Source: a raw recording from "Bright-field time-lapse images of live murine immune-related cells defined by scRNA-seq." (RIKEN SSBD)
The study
Single live mouse cells were filmed in bright field, then isolated by an automated cell picker and profiled by single-cell RNA sequencing, which gave each cell its type. One set covers three cell lines (T cell, leukemia, hematopoietic progenitor), apparently imaged as a mixture (inferred from the file name); another covers primary blood mononuclear cells.

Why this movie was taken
It is one of many single-cell recordings in a collection pairing label-free movies with sequencing-defined types. This cell was assigned to the hematopoietic progenitor line. No treatment, stimulus or control is recorded; medium, temperature and substrate are unknown. Nikon Ti2-E inverted microscope, 20x objective, transmitted light, one focal plane. Grey level is optical contrast and depends on focus; there is no reporter. 30 frames, 1 min apart, 0 to 29 min. The field is a 32 x 32 µm crop, enlarged 4x (0.08 µm per pixel as shown; original sampling 0.32 µm), with one fixed contrast and no frames dropped or averaged. The crop appears to be re-centred on the cell in each frame (inferred), so travel across the dish cannot be read. Nobody chose this recording for an event; it may be uneventful.

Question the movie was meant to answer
What do the outline, size, internal texture and optical contrast of a single cell of this type look like over about half an hour, and do they change?

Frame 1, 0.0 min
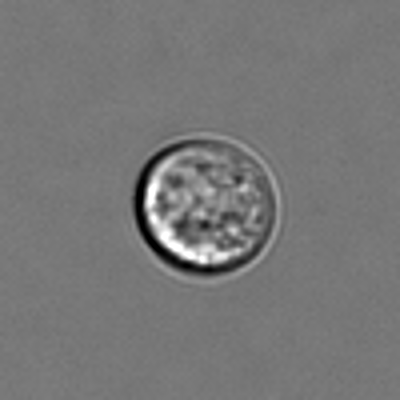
This is a single mouse hematopoietic progenitor, later typed by its transcriptome, resting as a nearly perfect sphere about 11 µm across. Progenitor lines like this usually grow in suspension. A contractile actin cortex under the plasma membrane balances internal osmotic pressure and rounds the cell up, while a large nucleus leaves a thinner shell of cytoplasm holding mitochondria, vesicles and other granules. Without stain, these parts appear only where their refractive index differs from their surroundings.

The cell looks intact at the start. Its margin is smooth and continuous, with no blebs, uropod or lamellipodium, so the cortex is probably under even tension and the cell is not visibly polarised for crawling. The interior is packed with micron-scale mottling, consistent with organelles and perhaps chromatin texture, but no nuclear border can be traced, and neither a metaphase plate nor a cleavage furrow is evident. The heavier shading along one side of the rim probably comes from oblique illumination or focus rather than a thickened cortex.

The recording asks whether this shape, volume and granularity hold over half an hour. Moving granules would suggest a fluid, active cytoplasm; blebbing, swelling or loss of contrast would suggest stress or death. One frame cannot establish viability.

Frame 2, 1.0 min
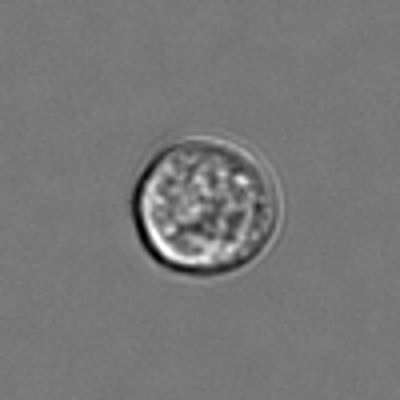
The progenitor's contents have changed arrangement within a minute while the cell keeps its size, about 11 µm across. Almost none of the earlier mottling can be matched to the new pattern. Motor-driven transport and jostling of organelles in a fluid cytoplasm could do this, but so could the loosely held sphere rolling, or a small focus shift bringing a different layer into view. The weaker rim contrast all around favours some focus change, so I would not read this as pure organelle traffic.

Opposite the heavily shaded rim, a curved boundary now sets off a thin crescent of granular cytoplasm from the central mass. It may be part of the nuclear edge, which could not be traced before, though one frame is not enough to say. The margin is also slightly less circular, with one short stretch flattened, perhaps from a small local difference in cortical tension. No bleb or protrusion has formed, and nothing suggests swelling or lysis.

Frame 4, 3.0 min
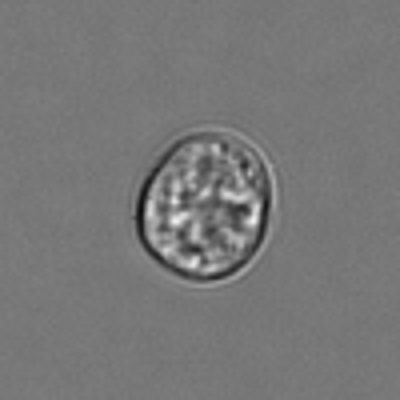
The progenitor is reshaping its surface, so the even cortical tension I inferred at the start no longer fits. By 2 min the margin is angular, with a flattened flank on the side that held the granular crescent. A minute later the cell is a blunt ovoid, roughly 12 by 10.5 µm, flattened along a different flank and faintly pinched where the crescent side meets the rounder end. Flat stretches that shift within a minute suit actomyosin tightening some patches of cortex while others yield, although an already uneven cell rolling over could show a similar sequence.

The flattening is not obvious shrinkage, since one axis lengthens as the other shortens. The contents turn over again, now with coarser, elongated patches, possibly organelles regrouping or surface folds. The crescent's inner boundary does not persist in place, which weakens the nuclear-edge reading. There is still no distinct bleb, lamellipodium or furrow, so I would not call this migration, division or death.

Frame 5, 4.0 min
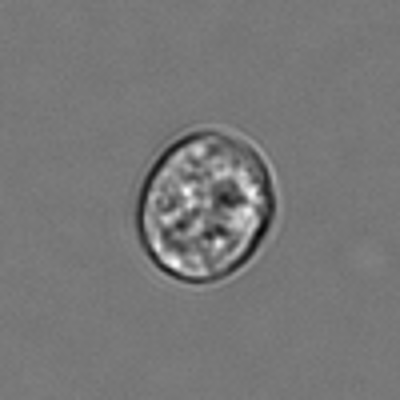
The progenitor keeps redistributing tension around its cortex, and one patch of surface now stands out as a blunt corner. The flank that was flat a minute ago has rounded out again. A different stretch, on the side that earlier held the granular crescent, has straightened, and where it meets the neighbouring curve the margin juts out by well under a micron. Probably actomyosin is pulling that flank taut while the adjacent cortex yields or begins to push out. A fixed corner rolling into profile would look much the same.

The cell is still a blunt ovoid, about 12.5 by 10.5 µm, so I see no clear volume change. Just inside the corner lies a patch about 2 µm across with a strongly contrasting border. It could be a vacuole, an organelle cluster or part of the nucleus, and with the interior again hard to match to the previous minute, I cannot choose. The corner is too small to call a bleb or pseudopod; whether it grows, retracts or moves around the rim will tell.

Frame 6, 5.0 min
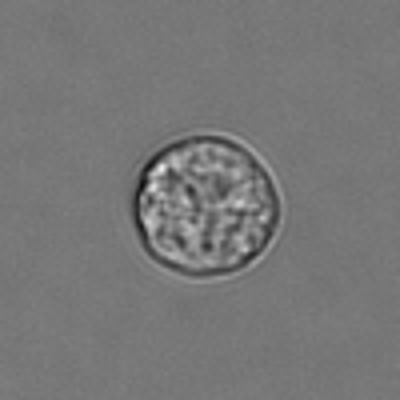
The progenitor has relaxed back toward a sphere: its long axis shortened from about 12.5 to 11.5 µm while the other axis widened from about 10.5 to 11.5 µm. The projected area stays nearly constant, so this looks like redistribution at roughly constant volume rather than swelling or shrinkage. The blunt corner and its taut flank are gone, leaving gentle angles in the rim, so the corner did not grow into a bleb or pseudopod. Probably actomyosin tension evened out around the cortex and internal pressure rounded the cell within a minute. An ovoid cell tipping so that its long axis points toward the viewer would also look rounder.

The strongly bordered patch inside the corner has also disappeared, and the contents are now finer and more even in contrast. A vacuole or nuclear lobe would have to be displaced or out of plane, so a transient organelle cluster or surface fold is somewhat more likely. The weaker rim suggests a focus change contributes. The smooth, continuous margin gives no sign of lysis.

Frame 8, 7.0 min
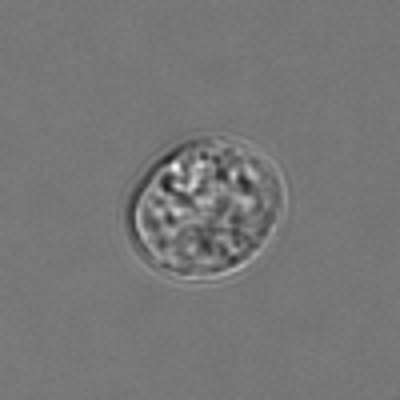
The progenitor has left the rounded state again, so the relaxation at 5 min was a pause rather than a return to rest. At 6 min it is still nearly round, but the flank on the heavily shaded side has begun to straighten. A minute later that flank is flat and the cell is an ovoid of about 12.5 by 11 µm, elongated parallel to it. Actomyosin probably tightened this patch while the ends yielded, though an uneven cell tipping over remains possible. The outline looks slightly larger, but the fainter, altered rim points to a focus shift, so I would not call it swelling.

Coarse, high-contrast patches now sit beneath the flat flank, perhaps crowded organelles or folded surface. At the end facing away from the flank, a narrow band just inside the margin looks smoother, possibly organelle-poor cytoplasm. If it bulges outward, a bleb or pseudopod becomes plausible; none has formed yet.

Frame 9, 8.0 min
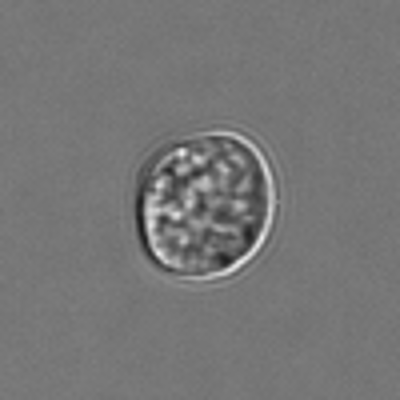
The progenitor stays elongated for a second minute, at about 12.5 by 11 µm, so the stretch of 7 min has not relaxed; instead its long axis has swung by roughly 20–30°. One flank letting go while a neighbouring one tightens could steer the axis in this way, but a lumpy cell turning in place would look the same. Projected size is little changed, which argues against swelling, and the sharper, stronger rim indicates another focus change.

The end with the smoother band shows no bulge: its margin is a continuous curve, with low-texture cytoplasm still inside it, so nothing supports a bleb or pseudopod there. Instead the flat flank meets the heavily shaded side at a faint corner, and a thin, granule-poor wedge lies under it. The opposite flank has straightened too, with two dense patches beneath it, probably as actomyosin tension shifted between cortical patches. The coarse patches from 7 min are largely replaced by finer, more even mottling, which focus alone could partly explain.

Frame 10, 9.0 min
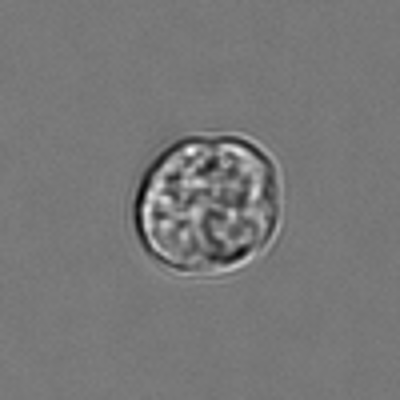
The progenitor's surface has become lobed, giving the first plausible sign of a bulge. Opposite the heavily shaded rim, a thin, low-texture crescent about 1 µm deep lies between the outer margin and a curved inner border, and the outline steps slightly where its lower end rejoins the body. Probably the cortex yielded there and pressure pushed out a shallow, organelle-poor cap, like an early bleb or broad pseudopod. The rim contrast has also changed, so a new focal plane, or a turning cell, may simply have exposed a lobe already present.

A shallow notch also indents the margin between two rounded shoulders, perhaps a locally contracted band of cortex or a surface fold. It has no partner on the opposite side, so it does not support cytokinesis. The two dense patches have given way to one curved dark band, possibly another fold or crowded organelles. At about 12 by 11 µm, measured along its oblique long axis, the cell is still an ovoid and shows no clear swelling.

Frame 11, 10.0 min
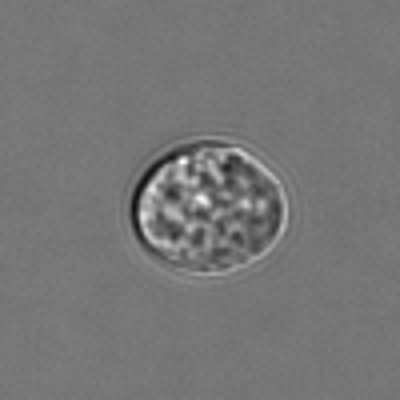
The progenitor has lost its lobes within a minute while remaining an ovoid of about 12 by 10.5 µm. Its long axis, already about 12 µm at 9 min, has not lengthened; it has swung by roughly 30–45°. With little change in projected area, this suggests either tension shifting around the cortex at roughly constant volume or the whole ovoid turning. The shallow notch is gone, which fits a brief cortical contraction or fold and further weakens any reading of division.

The pale cap can no longer be told apart from the body. Its inner border and step have vanished, and mottled cytoplasm now reaches almost to the margin at that end. The cell may have pulled the cap back, or granular cytoplasm may have flowed into it. The new long axis points toward that end, which slightly favours filling, but a lobe rolling out of profile would also explain the loss.

Beside that end, where the shoulder was rounded, a stretch of about 4 µm is now straight between two blunt corners, probably a newly tightened patch of cortex. The margin remains continuous, with no sign of lysis.

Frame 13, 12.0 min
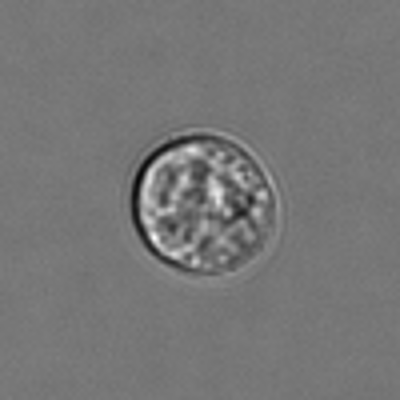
The progenitor passes through another brief bout of contraction and then rounds up, ending the elongation it had carried since about 7 min. At 11 min the outline is angular. Beside the straight stretch of cortex, the neighbouring margin swells into a blunt shoulder that ends in a small step, while the heavily shaded side flattens along two flanks. Probably actomyosin tightened those flanks and pressure pushed out the softer shoulder between them. A minute later the shoulder and step are gone and the cell measures about 12 by 11.5 µm, with only one gently flattened flank. Like the 5 min rounding, this suggests tension evening out at near-constant volume. Part of the mottling at 12 min resembles the 11 min pattern turned by about 30°, so the cell may also have turned in place and hidden the shoulder.

Small granules now line that flattened flank, and a dark, branched line lies inside the end opposite the shading, perhaps a surface fold or a gap between organelles. The rim there has faded, so focus changed too. Neither feature was evident a minute earlier, and there is no furrow or persistent bleb.

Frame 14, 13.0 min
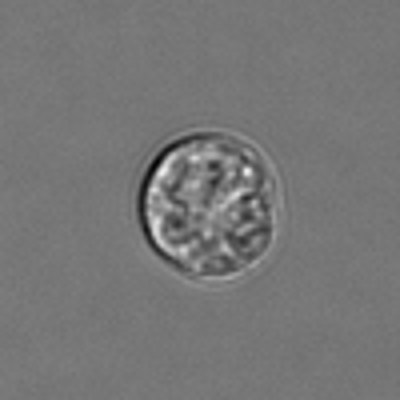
The progenitor is deforming its cortex again, so the rounding at 12 min was another brief pause. The flank that was flattened has curved out, and the end opposite the heavy shading has straightened instead, meeting the lower margin at a blunt corner. Beside this straight stretch, a thin, low-texture crescent well under 1 µm deep separates the granular contents from the outer margin. It resembles the pale cap at 9 min, so the cortex may yield repeatedly around this end. More of the internal pattern carries over from 12 min than in most minutes, with less than about 10° of turning, which argues against fast rolling here, although a lobe tilting into profile could still look similar.

A curved, sharply contrasted line now runs inward from near the crescent's lower end almost to the cell centre, where the dark branched line lay close by. I favour a surface fold or a seam between organelle-rich regions; a nuclear cleft is possible. It does not cross the cell or pair with an opposite notch, so it is not a cleavage furrow. At about 11.5 by 11 µm, size is little changed.

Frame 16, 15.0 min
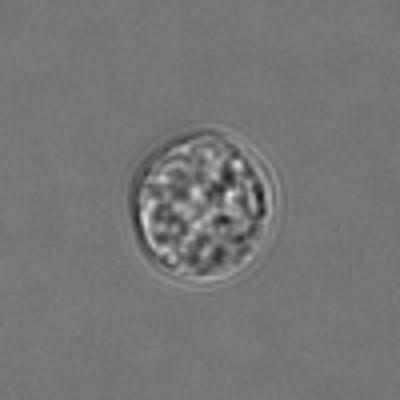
The progenitor keeps shifting tension around its cortex, and this bout moves from one side of the cell to another. At 14 min the heavily shaded side has drawn into a blunt corner with a straight flank above it. On the opposite side, the pale crescent is gone and small dense granules reach a stretch of margin that looks faint and interrupted. Granular cytoplasm may have filled the crescent as the cortex there yielded, but a tilted or defocused edge could also hide it. By 15 min that margin is continuous again, arguing against rupture, and two flattened flanks meet at a blunt peak, probably where softer cortex lies between tauter patches.

A lens-shaped structure about 3 µm long now lies just inside the formerly interrupted margin, perhaps a membrane fold or a flattened vacuole. The curved line of 13 min did not persist clearly, which weakens the nuclear-cleft reading. At about 12 by 11.5 µm, the cell shows no clear volume change, and a turning, uneven cell remains possible.

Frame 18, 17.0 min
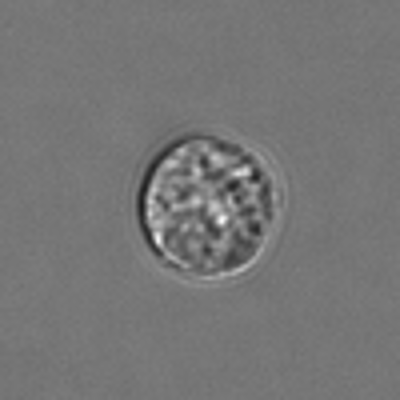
The progenitor evens out its cortical tension again and loses the 15 min peak within a minute, so this was another reversible deformation rather than a growing protrusion. At 16 min the cell is nearly round, about 11.5 µm across, with a straight flank and a tiny nick opposite the shaded side. By 17 min both have softened, leaving a slight ovoid of about 11 by 11.5 µm. The slightly smaller outline coincides with a stronger shaded rim, so focus prevents me from calling it shrinkage.

The lens-shaped structure breaks up into smaller marks at 16 min and is gone at 17 min. That favours a transient membrane fold over a stable vacuole, although a vacuole could have moved out of plane. Near the same side, each minute shows a bright granule with a dense neighbour, but they do not match well enough to be followed as one structure. The interior as a whole is no more alike between these minutes than between distant ones, so it cannot separate stirred organelles from a turning cell or a shifting focus. No furrow or persistent bleb appears.

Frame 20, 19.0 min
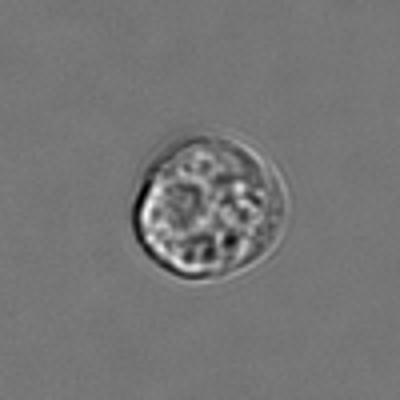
The progenitor is now pushing out a broad, shallow cap opposite the heavily shaded side, and this bulge grows over two successive frames. At 18 min a thin, low-texture crescent appears outside the granular body, ending in a small step above a straight flank. By 19 min it is roughly 1.5 µm deep, the step has smoothed, and fine granules lie in its lower part. Cortex probably yielded there, letting pressure drive in organelle-poor cytoplasm with granules starting to follow, as in a broad bleb or blunt pseudopod. The curved inner border may be the old cortex or the edge of the organelle mass. A turning lobe remains possible, but growth in place makes it less likely than at 9 min.

The flank above the shaded side has flattened, perhaps contracting, and the cell measures about 12.5 by 11.5 µm; changed focus prevents calling this swelling. A rounded, smoother area about 3 µm across, newly visible inside, could be a vacuole or part of the nucleus. The margin looks intact.

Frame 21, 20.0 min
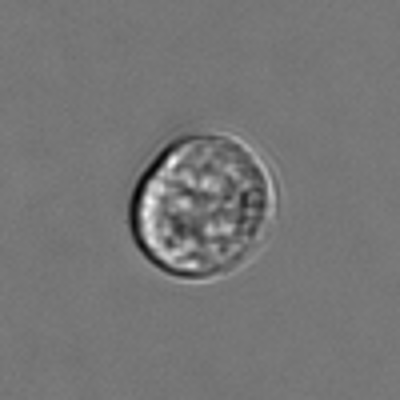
The progenitor has lost its cap within a minute, so the bulge that grew over 18 and 19 min was short-lived. The axis through it shortens from about 12.5 to 11.5 µm, and a row of small dense granules now lies close under the drawn-in margin. Probably actin reassembled beneath the bulging membrane and myosin pulled it back, while granules filled what remained. In other cells, blebs inflate in about 10–30 s and are drawn back over 1–2 min (PMC4632591), so the cap's short life suits a broad bleb better than a pseudopod meant for crawling, although its growth across two frames was slow for one. A lobe turning out of profile could still look the same.

Retraction looks incomplete or uneven: a small step remains, and the margin beyond it is faint and flattened. The flank above the shaded side stays taut and is now slightly dented, perhaps by continued contraction, and the cell is an ovoid of about 12 by 11 µm lengthened parallel to that flank. The rounded, smoother area is no longer recognisable, which weakens the vacuole or nuclear reading, although the stronger shaded rim means focus also changed.

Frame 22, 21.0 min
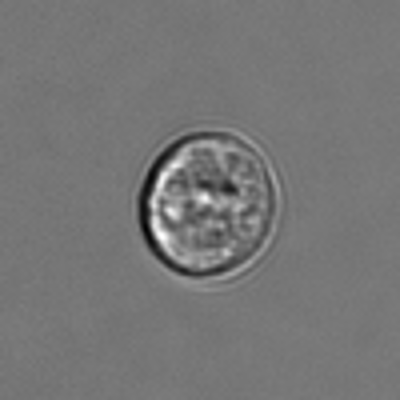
The progenitor has smoothed its outline after the bleb-like episode but has not rounded up: it remains an ovoid of about 12 by 11 µm. The dented flank above the shaded side now curves outward, so that local contraction relaxed within a minute while the overall elongation stayed. The step left by the cap is gone, and the margin beyond it, faint at 20 min, is now a continuous line. This suggests that retraction is complete and the surface there stayed sealed, although a fuller rim and halo all round show that focus changed and may have helped reveal that edge.

The row of granules under the drawn-in margin can no longer be made out. Instead, a narrow, low-texture band lies inside the lower part of that margin, and two dense patches sit above a bright spot near the cell centre. Organelles may have moved back inward as the cortex relaxed, but a different focal layer or a turned cell would look similar. I see no furrow, new bulge or clear volume change.

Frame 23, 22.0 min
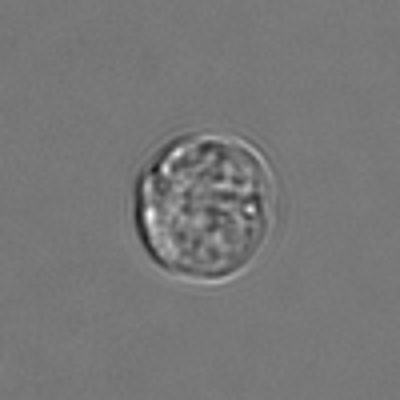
The progenitor breaks its smooth outline again, so the local evening at 21 min was one more pause between cortical contractions. This time the main change is on the heavily shaded side: a sharp notch, well under 1 µm deep, cuts into the margin. Below it the surface forms a broad, shallow lobe about 8 µm long, ending in a faint step. Probably actomyosin pinched a narrow patch while the cortex beside it yielded to internal pressure. A surface fold or lobe turning into profile could look the same, and the weaker shaded rim shows that focus changed too.

On the opposite side, a thin, low-texture crescent lies outside the granular contents, and the margin near its lower end is faint. A bright, dark-ringed granule about 1 µm across sits just inside, perhaps a vesicle or lipid droplet; I cannot link it confidently to the 21 min central spot. The two dense patches are gone. No constriction crosses the cell from the notch, so this is not cleavage, and at about 11.5–12 by 11 µm the cell is still slightly elongated and little changed in size.

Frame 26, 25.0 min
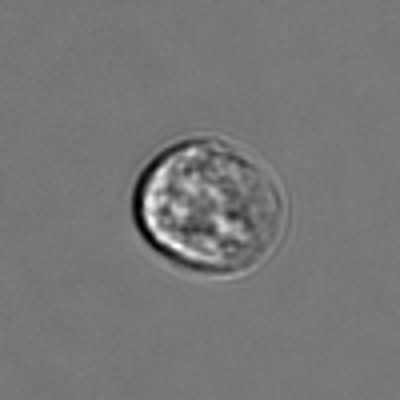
The progenitor is shifting its contents away from one end while that end bulges, its most sustained directional change so far. The notch and lobe on the heavily shaded side are gone by 23 min, so that pinch relaxed within a minute. The low-texture crescent opposite does not reset: it deepens from about 1 µm at 22 min to roughly 2–2.5 µm at 25 min. The cell is nearly round at 24 min, then lengthens to about 12 by 11 µm as its lower flank and the one beside the cap flatten.

Probably actomyosin tightened those flanks and drove organelle-poor cytoplasm against softer cortex. Growth over about three minutes is slower than a typical bleb, which inflates in about 10–30 s (PMC4632591), so an early, blunt pseudopod becomes more plausible, though no crawling can be read. An elongated bright patch near the centre appears in each of these minutes but cannot be matched as one structure, so it does not rule out a turning cell. The shaded rim strengthens steadily as the crescent deepens, so a focus change or slow tilting could exaggerate the cap. The margin looks intact.

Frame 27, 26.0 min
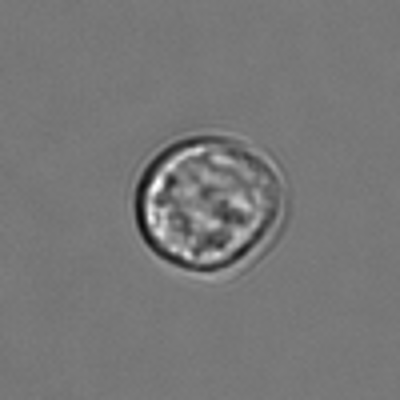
The progenitor has lost its deep, low-texture cap within a minute, so the bulge built up over 22 to 25 min did not become a lasting front. This weakens my pseudopod reading, but a bleb fits poorly too: blebs in other cells expand much faster than they retract (PMC7817837), whereas this cap grew over minutes and went within one. Mottled cytoplasm now reaches almost to the margin at that end, and the long axis has shortened from about 12 to 11.5 µm. Probably myosin tightened the cortex and pulled the bulge in while organelles spread back into it, or the cap tilted out of view.

The withdrawal is uneven. The cell's lower flank on that side has gone from curved to straight over about 4 µm and meets the end at a blunt corner, while a small step marks the upper edge, as if the cortex between them is still softer. The lower flank nearer the shading, flat a minute ago, is curved now, so the straight stretch could be the same flank carried round as the cell turned. The shaded rim now extends along the straight flank, with a faint line outside it, so changed focus or turning may hide some remaining cap. The bright central patch cannot be followed with confidence. The margin looks intact, with no furrow.

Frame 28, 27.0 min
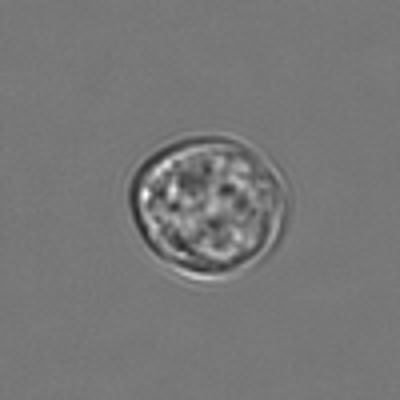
The progenitor shifts its cortical tension again. The flank that was straight at 26 min now curves out and its blunt corner has softened, so that contraction relaxed within a minute. Meanwhile the shaded side has narrowed to a blunt point between two flattened flanks, and the upper margin toward the former cap has straightened. Probably actomyosin tightened these stretches while the point and lower flank yielded. At about 12 by 11 µm, the slight lengthening is no evidence of swelling.

A dark, curved line now runs from inside the lower shaded flank to the bottom margin, setting off a thin crescent well under 1 µm deep. It could be a surface fold or a shallow lobe whose inner border is the edge of the organelle mass. The contents have become finer, with several discrete dense spots, perhaps organelle clusters. A weaker shaded rim means that focus or a tilting cell may contribute to both changes. The large cap has not re-formed, and the margin shows no rupture or furrow.

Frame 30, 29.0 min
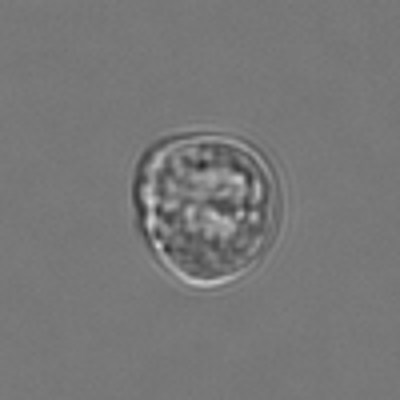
The progenitor ends the recording still reshaping its cortex. At 28 min it stretches to about 12.5–13 by 11 µm between flattened flanks. The thin crescent of 27 min widens to about 1 µm at the lower end away from the shading, favouring a shallow lobe over a fold. By 29 min the cell has shortened to about 12 by 11.5 µm. Mottled contents nearly reach the lower margin, while a low-texture crescent lies farther up, opposite the shading. Probably contracting flanks pushed organelle-poor cytoplasm toward whichever cortex was softer, though the altered rim means focus or turning could mimic this shift.

A shallow notch now indents the shaded side above a straight flank and blunt lower tip. A dark band inside stops short of the margins, so there is no sign of cleavage.

Over half an hour, outline and texture fluctuated without clear net volume change, rupture or lasting polarity. This fits a living cell with a restless cortex, but passive rolling cannot be excluded.

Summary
This mouse haematopoietic progenitor is a rounded cell in which internal pressure pushes against a contractile cortex, probably actomyosin, although neither force was measured. It began as a sphere about 11 µm across (0 min). From 2–3 min it alternated between angular or ovoid shapes and near-round pauses (5, 12, 16–17 min). Flattened flanks, corners and notches mostly lasted a minute or two, as expected if tension moves between cortical patches while softer neighbours yield. Overall elongation could last longer: the cell stayed ovoid from about 6 to 10 min and again from 20 to 22 min, while its long axis swung by tens of degrees. Low-texture caps appeared opposite the shaded rim at 9, 13, 18–19 and 22–25 min. The last reached 2–2.5 µm and was lost by 26 min. A shallow crescent was present again at 29 min, with a notch on the other side. Internal patterns one minute apart were mostly little more alike than distant ones, consistent with moving organelles, but also with focus change or turning; from 11 to 13 min part of the pattern was kept. The cell showed no cleavage furrow, evident rupture or lasting polarity. An uneven cell rolling passively remains a serious alternative to active contraction.

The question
The movie answers the question partly. The cell is a smooth-edged sphere to blunt ovoid, about 10.5–13 µm across, filled with micron-scale mottling and lacking a traceable nuclear border. Its outline changes repeatedly: round at 0 and 5 min, flattened and elongated at 7 min, straight-sided with a corner at 13 min, smooth but ovoid at 21 min, notched with a crescent at 29 min. Its size shows no clear net change, but one focal plane cannot give volume. Texture and contrast also change, most obviously in the rim, which is strong at 0 and 21 min and weak at 7 and 29 min. Focus contributes to this, so biological change cannot be separated out. Other recordings of this line also show flanks flattening and rounding within minutes, to differing degrees, so such reshaping is not unique to this cell. One cell cannot define its type.

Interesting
First, the caps recur on one side, suggesting a persistently soft cortex or weak membrane attachment there. Confidence is low, because that side also lies opposite the shading and optics could favour seeing caps there. Another progenitor of this line, filmed with a more even rim, shows pale crescents on several sides, even on two sides at once; crescents therefore do not depend on one-sided shading, but their one-sidedness here may. Rotating the illumination while imaging labelled membrane and F-actin in three dimensions would test this.

Second, the 22–25 min cap grew over minutes and vanished within one. Blebs in other cells expand in about 10–30 s and retract over 1–2 min (PMC4632591; the same asymmetry in PMC7817837), so I hold the bleb reading less firmly; a contraction-driven bulge or a tilting cell is possible. Confidence is low to moderate. Imaging every second, with and without a myosin II inhibitor such as para-nitroblebbistatin, which is not phototoxic (PMC4886532), would distinguish these.

Third, elongation outlasts the surface details, and its axis swings. Either the cell turns as a body, or tension moves around a cortex that stays uneven. Shape does not simply follow focus: strongly shaded frames can be misshapen (20, 25 min), weakly shaded ones round (16 min), and rim strength shows no significant link with elongation across the movie. Confidence is moderate for the lasting elongation and low for its cause. Z-stacks with beads fixed to the cell surface would separate turning from reshaping.

